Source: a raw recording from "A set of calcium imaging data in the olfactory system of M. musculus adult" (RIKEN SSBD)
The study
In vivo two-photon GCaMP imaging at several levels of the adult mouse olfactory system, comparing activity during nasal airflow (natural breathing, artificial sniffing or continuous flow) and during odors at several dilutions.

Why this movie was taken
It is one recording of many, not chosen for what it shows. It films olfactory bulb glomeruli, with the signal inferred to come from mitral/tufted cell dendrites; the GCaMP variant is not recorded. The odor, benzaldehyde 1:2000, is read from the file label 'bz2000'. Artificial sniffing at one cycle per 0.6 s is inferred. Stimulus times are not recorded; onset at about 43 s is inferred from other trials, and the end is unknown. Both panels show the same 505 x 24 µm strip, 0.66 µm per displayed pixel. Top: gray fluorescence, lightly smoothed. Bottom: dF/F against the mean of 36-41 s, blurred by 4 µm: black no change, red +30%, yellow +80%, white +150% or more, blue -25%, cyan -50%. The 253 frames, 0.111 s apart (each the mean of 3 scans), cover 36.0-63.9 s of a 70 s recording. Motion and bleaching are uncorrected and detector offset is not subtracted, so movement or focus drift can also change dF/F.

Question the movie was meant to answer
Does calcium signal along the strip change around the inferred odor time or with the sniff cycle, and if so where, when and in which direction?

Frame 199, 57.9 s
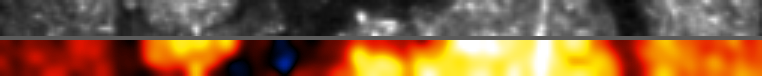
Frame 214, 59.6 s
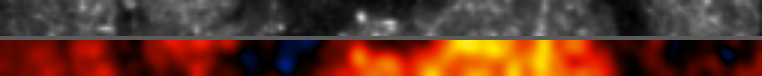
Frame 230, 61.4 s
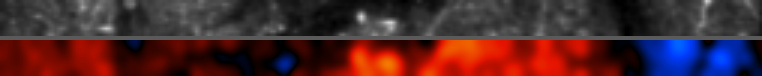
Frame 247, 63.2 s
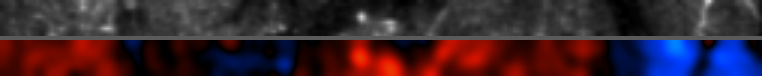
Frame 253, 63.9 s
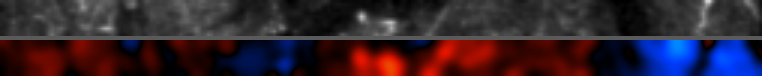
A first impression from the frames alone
The excited tufts shift to a new sniff phase while the far end glomerulus keeps its timing. Frames, as measured in the notes: after 55.8 s the neighbour, patch and core peak about 0.2 s earlier in the cycle, close to the troughs of the far end glomerulus, whose own beat does not shift. The opposition repeats to the end. Established: odor and mechanical airflow can drive sensory neurons at different sniff phases. Inference: one strip may carry two inputs per sniff, an airflow input at one phase and an odor input at another. Residual odor carried back on the outward half of the artificial sniff, or drive left after inhibition is removed, could place excitation at the opposite phase.

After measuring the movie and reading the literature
After odor ends, some glomeruli pulse between sniffs
In one recording, four of five odor-excited regions of a mouse's smell centre kept pulsing after the odor appeared to stop, but about 0.15-0.2 s earlier in the 0.6 s sniff cycle, while a nearby airflow-driven spot kept its timing.

First, what could not be tested: there is no second odor trial, no nose pressure and no odor trace, so the cause is inferred, and one of five odor-excited regions goes against the favoured cause.

Air was drawn through the nose in a regular artificial sniff (inferred). The left-end glomerulus beats with each 0.6 s cycle before, during and after the odor and keeps its timing within about 0.03 s, apart from a wobble at odor onset. It beats without odor and rises with the airflow step in the paired movie, so it serves as a clock.

The odor excites the neighbour, the patch, the core (two regions) and the right glomerulus. At 55.2-56.8 s the first four fire about three shortened cycles and end 0.15-0.21 s earlier. Of blocks with a usable beat, 609 of 616 advance by more than 0.1 s; none of 261 does in the clock, nor any of 30 in the right glomerulus. Control times give at most 0.06 s; motion, saturation, gamma and three-scan averaging do not explain it. The observation is real. Two corrections: patch and core were already nearly opposite the clock late in the odor, and the new phase keeps drifting later.

In the airflow movie neighbour and patch beat in step with the clock during the air step, so airflow drive does not supply the late phase. What remains is lasting excitation that falls near the clock's peak and recovers between. Washout is the plainest mechanism: an inhalation that brought odor now brings clean air. Sniff-locked inhibition predicts the same phase; bigger clock beats did not significantly go with deeper beats elsewhere, but 11 cycles are few. An outward half-sniff is undocumented.

During odor the four beats slide earlier. The component that turns the early beat into the late one peaks at 0.41-0.46 s, near the post-odor phase, as accumulating retained odor would produce. After correction for signal size this holds in the core only. The right glomerulus fits neither phase. The hint is therefore weak.

Short and Wachowiak (PMC6597857) described suppression by clean-air inhalation, suggested removal of odor inside the nose, and attributed post-odor transients to incomplete clearance. I found no report of a phase advance at odor offset beside an unshifted reference, but the likely source paper (Iwata et al. 2017) could not be read. Repeats, an odor sensor at the nose, reversed or continuous flow, and imaging of sensory axons would decide.

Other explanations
1. Sniff-locked inhibition from airflow-driven glomeruli such as L (25%), chopping a lasting excitation. For: L goes from -13% to +12% then +25% at the shift; final phases oppose L. Against: larger L beats do not go with deeper beats elsewhere (11 cycles, raw rho -0.32 to 0.30, p at least 0.34; detrended -0.59 to 0.12, p at least 0.06), and in the air movie N and patch beat in phase with L. The test is weak and the air movie lacks lasting excitation, so not excluded.

2. Odor carried back on an outward half-sniff, the reader's idea (15%). For: near-opposite phase. Against: outward flow is undocumented. Phase alone cannot separate it from washout. R's failure to shift counts against it too.

3. Changed mitral/tufted response latency (13%). For: odor-evoked phase advance in mitral cells is known; regional differences such as R's are allowed. Against: shift is fast and shared by four regions; weakening odor would be expected to delay (established expectation, not tested here).

4. Airflow input taking over: disfavoured; airflow phase is L's (0.2 s) and pre-odor N and patch beats are at 0.12-0.14 s, not 0.4-0.48.

5. Motion, saturation, display or timing artefact (2%): rejected.

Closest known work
Nearest: PMC6597857 (passages opened), Short and Wachowiak 2019, artificial inhalation with two-photon GCaMP of mitral/tufted cells. Same: suppression by clean-air inhalation in 21/231 superficial tufted and 2/89 mitral cells; they suggest nasal odor driving basal activity that each clean inhalation transiently removes, and ascribe small post-odor transients to incomplete clearance. Differs: 0.25 Hz inhalation; in the passages read, no phase change at odor offset beside an unshifted reference. That phase change is what is left as new.

PMC7378796 (passages opened): sniff-locking and odor-evoked phase shift in putative mitral cells; not at offset.
PMC3578271 (passages opened): OFF responses, 2% of glomerular regions; no sniff phase in the passages.
PMC9008203 (passages opened): review, inhaled versus exhaled odor by phase; no such recording in the passages.
PMC6397952 (passages opened): concentration steps across sniffs; no between-sniff beat in the passages.
PMC3027679 (passages opened): simulated nasal airflow changes odor responses; no offset phase in the passages.
PMC4208450 (keyword search, no match). PMC3626767: not opened, abstract only.

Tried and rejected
- 0.4 s delay instead of advance: rejected, beats shorten for about three cycles.
- Motion, chance, frame timing: rejected. Saturation, gamma, panel choice: rejected.
- Airflow input alone revealed after odor: wrong phase.
- Shift in all excited regions (my first wording): wrong, R does not shift.
- Inhibition by L, beat by beat: no significant link, but only 11 cycles.
- Gain loss as the cause of the drift during odor: predicted phase does not match, but normalisation weakens the two-component match in N and patch.
- Same shift in the air movie: absent in L and R; N, patch and core too weak to test.

